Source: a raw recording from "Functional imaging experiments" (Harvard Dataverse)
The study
Two-photon imaging of one mushroom body output neuron type (MBON03, MBON04 or MBON22) in 27 tethered Drosophila, each recorded in five 5-minute trials. Labels are inferred to mean single-housed, group-housed, or single-housed with no second fly introduced.

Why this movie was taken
This adult female, head-fixed on an air-supported ball, is inferred to be single-housed and never given a second fly. This is epoch 3 of 5, about 14 min after epoch 1 began; the file says "during", but the fly is alone. There is no timed stimulus, and walking is not shown. Neurites of MBON22 (MBON-calyx) are seen in one plane, in three panels of the same field: top, GCaMP6s (green, calcium); middle, dF/F, black (0 or less) through purple and orange to pale yellow (2 or more), F0 being each pixel's 20th percentile; bottom, tdTomato (magenta, calcium-insensitive). 0.386 µm/pixel; 300 frames 1.00 s apart, each the mean of 8 raw frames, aligned on tdTomato and smoothed; edges exposed by alignment are filled by reflection. Focal drift, deformation and bleaching are uncorrected, so changes shared with tdTomato may not be calcium. The authors excluded the first minute because of a possible effect of scanning onset.

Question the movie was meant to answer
Does calcium in MBON22 neurites change over five minutes in a fly kept alone, and if so where and when?

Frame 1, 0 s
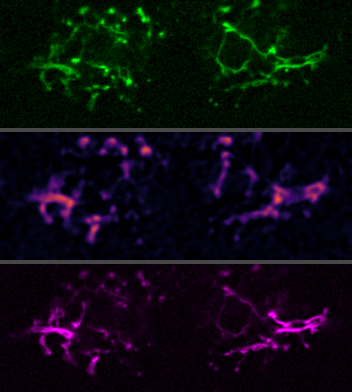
MBON22 is a mushroom body output neuron serving the calyx, where projection neurons deliver mainly olfactory input to Kenyon cell dendrites. In other work its dendrites lie in the calyx, the posterior pedunculus and the lateral horn, and its terminals project to the crepine on both sides of the brain (PMC4273437). Here two mirror-like arbors flank a neurite-poor gap, probably the midline, with centres only about 70 µm apart. That is probably too close for the two calyces and fits the crepine better, so these may be output branches, and each arbor may mix branches of both hemispheres' neurons. The section cuts them into cables, loops and isolated swellings. When they depolarise, voltage-gated channels can admit calcium, which brightens GCaMP6s; its slow decay blurs individual spikes. With no second fly and no timed stimulus, the recording tests for ongoing activity or slow drift in an isolated fly.

GCaMP6s is already detectable throughout both arbors, but dF/F is patchy, about 1 in the thick branches and several swellings, while the bright thin loop in one arbor is near baseline along much of its length. Because F0 is each pixel's own low value over the recording, these patches mark places that are dimmer at other times. Calcium may be locally raised, but the thick branches with high dF/F are also among the strongest in tdTomato, so they may simply be well in focus now. An effect of scanning onset is also possible, so this pattern is not yet evidence of a calcium event.

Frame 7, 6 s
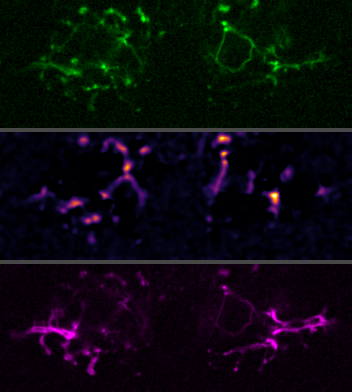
MBON22's thick branches lose GCaMP6s signal over the first 4 to 5 s, most likely as a response to scanning onset. Their dF/F drops from about 1 to near baseline in both arbors, steepest in the first second, while tdTomato there stays strong and keeps its shape. Focus alone, favoured in the earlier note, therefore explains this poorly. Four other recordings of this fly open with the same early fall, clear in three of them and small in the last, again with far less change in tdTomato, which ties it to the start of the scan rather than to a chance bout of firing. The distal swellings barely change, so the loss is strongest in the main branches. Whether laser light briefly alters calcium there or only the indicator's fluorescence cannot be told, and this lies within the excluded first minute.

The change between 5 and 6 s is different: the tissue probably shifts through the imaging plane. A forked neurite in one arbor and altered branch junctions in the other appear in tdTomato as well as GCaMP6s, so the new dF/F hotspots are not evidence of calcium entry.

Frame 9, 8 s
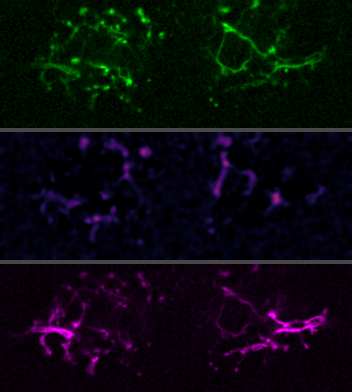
MBON22 shows no convincing new calcium entry here; its neurites probably move back through the imaging plane. The displaced section persists at 7 s, then changes abruptly by 8 s: the forked neurite largely disappears from both GCaMP6s and tdTomato, while finer beaded branches appear around it. In the opposite arbor, the branch joining the thin loop to the thick process reappears in both markers. The fork's loss within a second or two of its appearance supports the earlier reading of movement and suggests a brief, at least partly reversible displacement rather than slow drift. Muscle contraction or a postural adjustment could push the brain this way, but neither is shown.

The hotspots at the fork and branch junctions fall to roughly 0.5 to 1 dF/F as this anatomy changes, too closely coupled to be read as calcium clearance. The thick branches remain strong in tdTomato yet have only low dF/F, so their earlier calcium elevation has not clearly returned.

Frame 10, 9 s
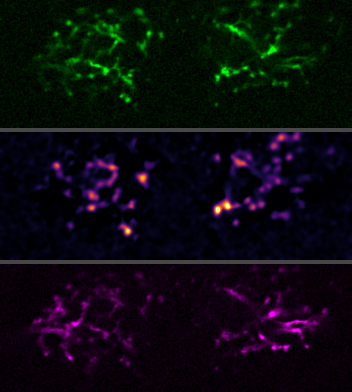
MBON22's neurites probably shift through the imaging plane again, in both arbors within one second, and no calcium rise can be separated from that movement. The thin loop is no longer recognisable in either marker, and a beaded branch with swellings now lies where its lower edge was. In the opposite arbor, the thick process dims and gives way to finer branches.

The strongest dF/F, near 2, is in swellings facing the gap between the arbors. They brighten in tdTomato as well, almost in proportion, so they have probably just entered the section, and a low F0 from times when they were absent inflates their dF/F. Their tdTomato is modest beside bright GCaMP6s, but the loop had the same imbalance before the shift, so it is a standing property of these neurites rather than a sign of added calcium. The thick branches show almost no dF/F, yet they have lost about half their tdTomato, so a rise in them could be hidden and their activity cannot be judged here.

The earlier reading of a return movement now looks too simple: the tissue has not settled.

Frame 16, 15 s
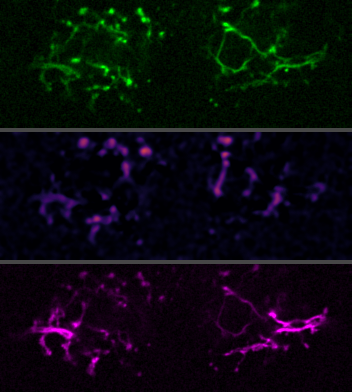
MBON22's neurites probably make one excursion through the imaging plane and return, with no separable calcium event. From 9 to 12 s both arbors move further from their starting section: the thick process loses ground to a curved branch in tdTomato, while dF/F climbs to 2 or more in several swellings. The movement then reverses. By 13 s both the anatomy and the dF/F pattern closely match those at 9 s, by 14 s most hotspots have collapsed, and at 15 s the thin loop and thick processes are back in both markers.

That dF/F returns with the same section suggests it follows position. GCaMP6s stays nearly proportional to tdTomato in the hotspots throughout, which supports this. The main branches fall to roughly a third of their usual tdTomato at 12 s, so they cannot report either way. The dF/F left in one side of the loop and one thick branch is modest, and that branch has also strengthened in tdTomato. A postural or muscular push is plausible but unseen. The earlier doubt about a return was premature: the displacement is largely reversible, though it recurs.

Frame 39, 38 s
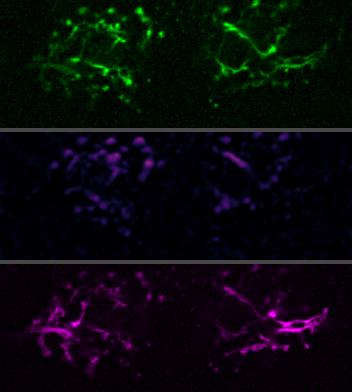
MBON22 probably has a real calcium rise here, in the main branches of both arbors together. Between 16 and 20 s, dF/F in the thick branches climbs to about 1, is lower by 23 s and is near baseline by 26 s, while tdTomato there changes little. By 30 s the section again resembles that at 15 s, yet these branches stay low, so position alone explains the event poorly. The swellings facing the gap barely change during the rise, which suggests calcium entry concentrated in the main branches. If these are MBON22's terminals, known from other work to reach both sides (PMC4273437), spikes in one neuron would raise calcium in both arbors, so their joint rise does not require separate drive to two hemispheres. The fall fits activity ending, calcium clearance and GCaMP6s decay.

This differs from the opening decline: it has a gradual onset well after scanning began. The modest branch signal at 15 s may have been its beginning.

Between 34 and 38 s, one side of the loop fades in both markers and fine branches appear: movement again, not calcium.

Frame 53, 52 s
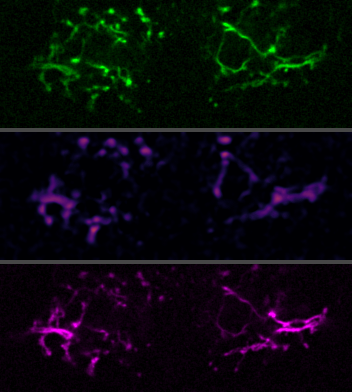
MBON22 probably has another calcium rise in the main branches of both arbors. Their dF/F stays near baseline through 47 s, begins to climb in both by 50 s and reaches about 0.6 by 52 s. In the paired process GCaMP6s brightens while tdTomato barely changes; in the opposite branch tdTomato also strengthens by about a third, so movement adds to its rise. A nearby process in one arbor rises with them.

The tissue also shifts back and forth, but position explains this poorly: the thin loop was in section at 40 and 43 s, much as now, while the main branches stayed dark. The loop's own dF/F was already raised then, so its present signal is probably mostly movement.

Most swellings facing the gap again change little, suggesting that calcium entry favours the main branches, perhaps because they belong to a different compartment of the neuron. With the event near 19 s, this makes a second rise that scanning onset cannot easily explain, and strengthens the case for recurrent activity without a second fly. The drive could be tied to arousal or unseen walking. The fall has not yet been seen.

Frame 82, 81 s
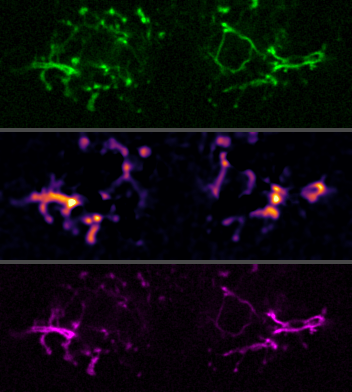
MBON22 probably completes two separate calcium rises and begins a third, in the main branches of both arbors together. The small rise of 50 to 52 s falls almost to baseline by 54 s. A larger one follows from 55 s, peaks near 58 s at about 1.3 dF/F, holds around 1 to 63 s, then falls by 66 s. The next climb starts at about 69 s and returns to a similar level by 76 s. In the paired process tdTomato changes little from 52 to 76 s, so focus explains this poorly. The middle elevation lasts about 9 s, suggesting sustained or repeated firing rather than one brief burst. The drop within about 3 s fits activity ending, followed by calcium clearance and GCaMP6s decay.

The 81 s peak, near 2 at a few spots, is mixed. The loop changes shape and thick branch ends strengthen in tdTomato while parts of the paired process leave the section, so movement probably inflates those hotspots, on top of a rise already present at 76 s. Swellings facing the gap stay comparatively steady, which again favours calcium entry in the main branches. This activity now extends past the excluded first minute, making scanning onset an unlikely sole cause.

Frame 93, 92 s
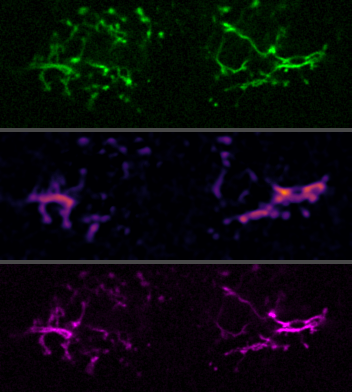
MBON22 probably holds calcium high in its main branches from 76 to at least 92 s, longer than the previous rise, which suggests sustained or repeated firing. Between 81 and 87 s GCaMP6s in these branches eases by a modest amount in both arbors, then recovers by 90 s to roughly 1.2 to 1.5 dF/F, never reaching baseline. This could be a lull in firing, but is too modest to call a separate event.

The brightest spots of 81 s shrink as the loop and thick branch ends change shape in tdTomato, supporting the reading that movement inflated them.

From 90 to 92 s dF/F in one arbor drops to about 1 while the other keeps about 1.2. The first arbor's thick branch also loses tdTomato, and relative to tdTomato GCaMP6s eases by the same small amount on both sides. The asymmetry is therefore probably a change of section, and the two arbors' calcium stays matched. The swellings and loop fade as well, but there the two markers fade together, so this is movement rather than calcium loss.

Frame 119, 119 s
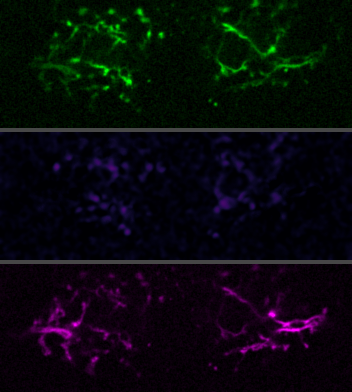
MBON22 probably keeps calcium high in its main branches until about 110 s, then loses it in both arbors together. The arbor that had dimmed at 92 s keeps about 1.1 to 1.3 dF/F from 94 to 102 s, matching its partner. Short dips near 99 s and 106 to 107 s appear in both arbors at once, so firing probably waxes and wanes within the elevation. Main-branch dF/F eases by 110 s, roughly halves by 116 s and reaches baseline by 119 to 120 s.

tdTomato falls by less than a fifth while GCaMP6s dims far more in the main branches, making this the clearest separation of calcium from focus so far. Raised since about 70 s, this is the longest elevation yet. It suggests sustained or repeated firing that ends in MBON22 as a whole; the roughly 9 s fall leaves room for firing to taper before clearance and GCaMP6s decay finish.

The side branches and small bulbs attached to the main branches fall with them. The loop and gap-facing neurites instead keep bright GCaMP6s, in steady proportion to tdTomato. Their faint dF/F at 119 s is probably residual movement, and they may belong to a different compartment or another labelled neuron.

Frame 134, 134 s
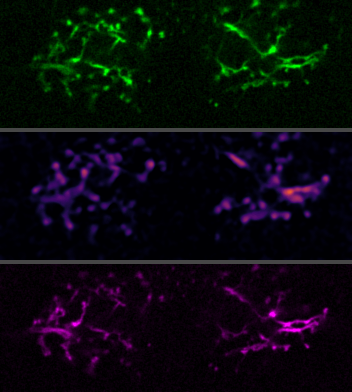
MBON22 probably begins another calcium rise, in the main branches of both arbors together, after about 8 s near baseline. These branches stay dark through 127 s, rise at 128 s, reach roughly 0.4 to 0.6 dF/F by 129 s, hold about there at 131 s and climb to a peak at 133 to 134 s, about 1.1 in the paired process but only about 0.5 in the opposite branch. A joint onset within about a second fits branches of the same neurons filling with calcium as firing resumes. The unequal dF/F is mostly a matter of section: the weaker branch is dimmer in tdTomato, and relative to tdTomato GCaMP6s rises equally on both sides.

The loop behaves differently: its hotspots come and go at 121, 127 and 134 s as its thin side fades, with the two markers changing together, so movement explains them. At 121 and 127 s the section resembled the present one while the main branches stayed dark, so position explains their rise poorly. The beaded branch, side branches and small bulbs attached to the main branches brighten too, so calcium entry extends along that tree, whereas the swellings facing the gap show no rise that tdTomato does not share.

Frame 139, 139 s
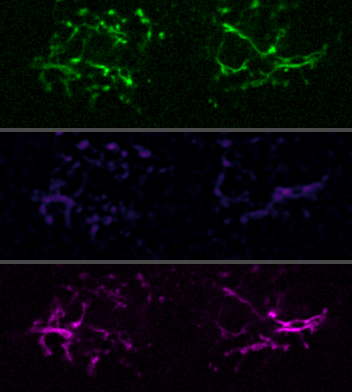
MBON22 probably loses calcium again in the main branches of both arbors, ending a weaker and shorter rise than the one that ended near 119 s. At 135 s GCaMP6s drops by a similar fraction in both arbors relative to tdTomato. In dF/F the step looks larger in the paired process, from about 1.1 to 0.65, only because it is better in section. Both arbors recover slightly at 136 to 137 s, then decline together to roughly 0.3 to 0.4 dF/F by 139 s, still above baseline. tdTomato in these branches stays strong and keeps its shape, so the fall fits firing weakening, followed by calcium clearance and GCaMP6s decay. The elevation has lasted about 11 s from its onset at 128 s, perhaps a brief bout of firing with a lull near 135 s.

Movement overlaps it: the loop's thin side returns in both markers from 136 s, so its faint new dF/F is probably positional. The swellings facing the gap fade in both markers too, so their loss also fits a changing section rather than falling calcium.

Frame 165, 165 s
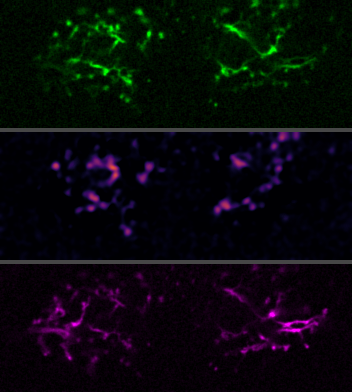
MBON22's main branches probably finish losing calcium by 143 to 144 s and then stay quiet in both arbors, at baseline in every frame through 165 s. At 148 and 152 s the section resembles that at 139 s, with these branches still strong in tdTomato, so their low dF/F most likely reflects weak drive rather than lost focus. By 165 s one arbor's thick branch has also dimmed in tdTomato, so part of its GCaMP6s loss is positional, but relative to tdTomato its GCaMP6s is still at its floor.

The finer neurites instead move in and out of the plane. Nearly the same hotspots appear at 143, 156 and 165 s, fading between, and they come as the loop's thin side vanishes in both markers and its upper limb thickens. A postural or muscular push is plausible but unseen. GCaMP6s and tdTomato rise and fall in proportion in these hotspots, so even the stronger ones at 165 s need no added calcium. A quiet main tree beside bright, moving swellings shows that dF/F alone misleads in these neurites.

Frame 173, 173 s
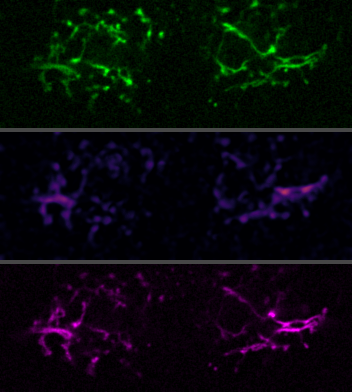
MBON22 probably begins a new calcium rise between 167 and 168 s, ending more than 20 s of quiet in its main branches. In one arbor the thick paired process climbs from baseline to about 0.7 dF/F at 168 s and about 1.1 by 170 s, while tdTomato there stays strong and keeps its shape. The opposite thick branch shows little dF/F because it is partly out of section; relative to tdTomato its GCaMP6s rises in the same second and by the same amount, so it does not lag. Side branches and small bulbs of the main tree light up in the same frames without an obvious tdTomato change, so calcium reaches them too.

Between 170 and 172 s the tissue moves back: the loop's thin side is restored in both markers by 173 s and the gap-facing hotspots collapse. The paired process dips meanwhile, and GCaMP6s relative to tdTomato eases slightly in both arbors, so a small lull may underlie it. By 173 s both thick branches show raised dF/F, higher in the paired process. Similar sections at 148 and 152 s were dark, so activity has probably resumed, and refocusing explains mainly the catch-up of the opposite branch.

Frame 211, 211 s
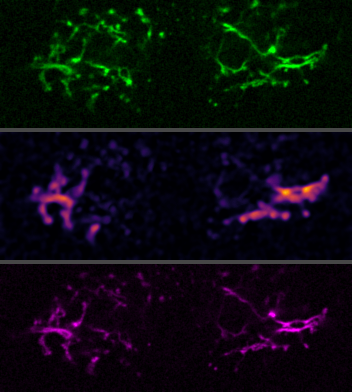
MBON22 probably completes one calcium rise, holds a low plateau, and starts a larger rise, with the main branches of both arbors acting together. The rise under way at 173 s peaks near 178 s at about 1.3 to 1.6 dF/F, dips at 180 s, and falls by 185 s. It does not return fully to the quiet level seen before 167 s: until 203 s the paired process keeps about 0.3 to 0.6 dF/F, and relative to tdTomato GCaMP6s stays raised in both arbors, as if weak firing continued. The branches then jump to about 1.9 in the paired process by 206 s, with the opposite branch near 1.2, halve for a moment at 208 s, and are high again by 210 to 211 s. tdTomato there barely changes across this jump and dip, so refocusing looks minor. Drive that switches between several levels fits best.

The beaded branch beneath the paired process joins in, while the loop and most gap-facing swellings stay near baseline although well in section. Their GCaMP6s is bright beside weak tdTomato, a proportion about sevenfold that of the quiet main branches, and it hardly varies. A separate compartment would need calcium held high without fluctuating, so another labelled neuron looks at least as likely. The residual loop hotspots at 186 and 192 s are probably positional.

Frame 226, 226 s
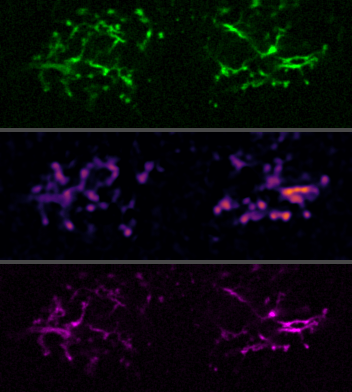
MBON22 probably holds calcium high in the main branches of both arbors until about 223 s, then begins to lose some of it. Raised without a break since 210 s, this is a long elevation that suggests sustained or repeated firing. Small swings ride on it. At 213 s one arbor's thick branch brightens as the paired process weakens, while GCaMP6s relative to tdTomato stays steady in both, so that swing is movement. At 221 s the paired process peaks near 2 dF/F as the loop's thin side fades, and here both arbors rise slightly relative to tdTomato, so a modest calcium increase probably joins the movement.

By 226 s the thick branch drops from about 1.2 to 0.6 dF/F, while the paired process keeps about 1.3. tdTomato is weaker and blurrier in the former but still strong in the latter. Allowing for that, both arbors have lost about a quarter of their rise, so clearance has started on both sides and the asymmetry is mostly defocus. The new loop and gap-facing hotspots come with the changed section. Before that, those neurites stayed near baseline through the elevation, which again fits a separate compartment or another labelled neuron.

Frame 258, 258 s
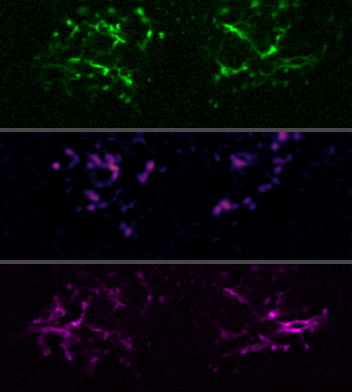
MBON22 probably lets the long calcium rise subside in steps to a trough near 238 to 243 s, then completes a shorter rise before 258 s, in the main branches of both arbors. The thick branch recovers to about 1.1 dF/F at 230 s, so its dimming at 226 s was partly a brief lull and partly defocus. Both main branches then fall, rebound at 236 s and fall again by 238 s. At 242 s their dF/F looks close to baseline in one arbor, but relative to tdTomato GCaMP6s is still raised in both, so calcium has probably not cleared completely. From 244 s the paired process climbs again, to about 1.1 by 246 to 252 s with the thick branch near 0.5 to 0.7; both fall after 253 s and are dark by 257 to 258 s.

tdTomato shows nearly the same section at 226 and 258 s and is only slightly weaker, yet GCaMP6s has dimmed sharply in both main branches and the beaded branch beneath the paired process. Loss of calcium as firing stops therefore fits far better than focus. The loop and gap-facing neurites keep bright GCaMP6s and modest, probably positional hotspots at both times, which again suggests a separate compartment or another labelled neuron.

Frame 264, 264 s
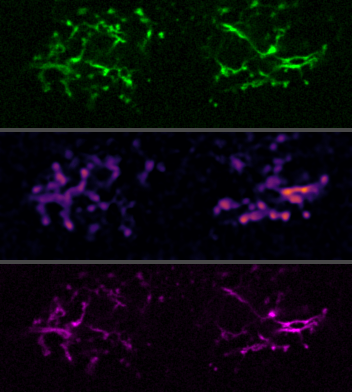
MBON22 probably begins another calcium rise in the main branches of both arbors, after about 4 s of complete quiet. The paired process is dark through 260 s, shows a faint trace at 261 s, then jumps to about 1 dF/F by 262 s and about 1.2 by 264 s. The beaded branch beneath it joins in. The opposite thick branch with its side branches climbs to only about 0.5 dF/F, but it is the dimmer in tdTomato, and relative to tdTomato its GCaMP6s rises in the same second and by almost the same amount. The two arbors therefore remain matched. The dip at 263 s is very small and also touches the gap-facing neurites, so it need not be a lull in firing.

All these processes were already in section in tdTomato at 258 s and change far less there than in GCaMP6s, which goes from faint to bright. This is among the cleanest onsets so far, fitting firing that resumes and admits calcium. The gap-facing neurites and loop held modest dF/F before the rise and do not join it, strengthening the case for a separate compartment or another labelled neuron.

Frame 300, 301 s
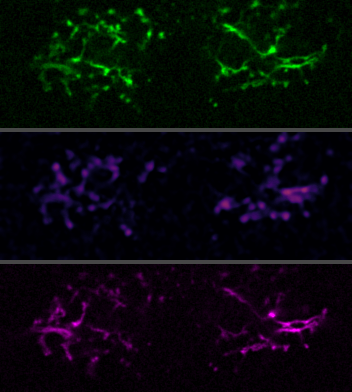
MBON22 probably keeps calcium high in the main branches of both arbors through 276 s, with a peak near 268 s and a brief dip at 270 to 271 s, loses much of it by 284 s, and starts one more rise before the recording ends. At 289 s dF/F in the thick branch is near baseline and the paired process keeps about 0.6, but the thick branch is the dimmer in tdTomato. Relative to tdTomato both still hold a similar, modest elevation, so this trough is not full quiet. From 290 s both climb, peaking near 294 s at about 1.4 in the paired process, and by 301 s they have eased to roughly 0.4 and 0.7 without reaching baseline. tdTomato keeps nearly the same branches and strength, so changing activity fits better than focus.

The loop's gap-facing junction and upper limb tip do the reverse, strongest at 283 to 289 s and weaker at 270 and 295 s. GCaMP6s and tdTomato change together there, so this is movement rather than opposing activity. Its recurrence when main-branch calcium is low suggests that brain position varies with the fly's state.

Calcium in this lone fly therefore changes repeatedly in the main branches until the recording stops. In other flies, brain-wide activity rises with spontaneous walking (PMC10168698), but without walking data the source of the drive here remains unknown.

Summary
MBON22 has dendrites in the mushroom body calyx, pedunculus and lateral horn, and in other work its terminals reach the crepine on both sides of the brain (PMC4273437). The two arbors here, about 70 µm apart, are probably such bilateral output branches. When they depolarise, calcium can enter and brighten GCaMP6s, while tdTomato reports only which neurites are in section. In this lone fly, calcium probably rises about ten times in the main branches of both arbors, at about 16–25, 50–53, 56–65, 69–118, 128–141, 168–184, 204–237, 244–255 and 262–283 s, and from 290 s to the end. The longest elevation carries several short dips, and the 204–237 s one nearly halts at 208 s. Calcium reaches its floor at about 120–127, 144–167 and 257–261 s and is close to it from about 26 to 48 s, but only partly recedes at 185–203, 238–243 and 284–289 s. The varied durations suggest anything from brief bouts to sustained or repeated firing, followed by calcium clearance and GCaMP6s decay. The fall in the first 5 s is most likely tied to scanning onset, since this fly's other recordings open in the same way. The tissue also shifts repeatedly through the plane, so loop and gap-facing hotspots (6–15, 143–165 s) are positional.

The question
Yes, calcium very probably changes, repeatedly, in the thick branches of both arbors, their side branches and the beaded branch beneath the paired process. The best evidence is the fall from 110 to 120 s, the rise from 203 to 206 s with its dip at 208 s, the fall from 253 to 258 s and the onset at 260–264 s: GCaMP6s changes strongly while tdTomato keeps nearly the same branches and strength. The rises are larger in the second minute and the last two than in the first and third, and the highest come near 222 and 268 s, but the return to the floor at 257–261 s argues against slow drift. Scanning onset cannot explain the later rises. In the loop, gap-facing neurites and most swellings, GCaMP6s follows tdTomato, so no calcium change is detected. One fly without walking data cannot show the cause or any effect of isolation.

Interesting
1. Both arbors rise and fall together: relative to tdTomato their GCaMP6s correlates at 0.99 with no lag at 1 s resolution, and apparent inequalities come from section and F0. The simplest reading is that each neuron's terminals enter both arbors; common input, perhaps linked to arousal or walking, could add to this. I am sure of the synchrony and moderately sure of the reason. Labelling one hemisphere's neuron alone, with faster imaging and ball tracking, would test it.

2. The loop and gap-facing neurites have bright GCaMP6s, weak tdTomato and no part in the main rises (119, 211 s). Their GCaMP6s relative to tdTomato is about sevenfold that of the quiet main branches and almost constant. Another labelled neuron, or a compartment with steady high calcium, could explain this. I am sure of the difference and unsure which explanation holds. Single-cell labelling and volumetric imaging would separate them.

3. Brain position shifts recurrently and partly reversibly, sometimes within a second (5–9 s), and it covaries moderately with main-branch calcium (correlation about 0.45). The same behavioural state, such as walking or a change of posture, could move the brain and drive MBON22. The movement is clear; the shared cause is a guess. Simultaneous body video and tdTomato volumes would test it.

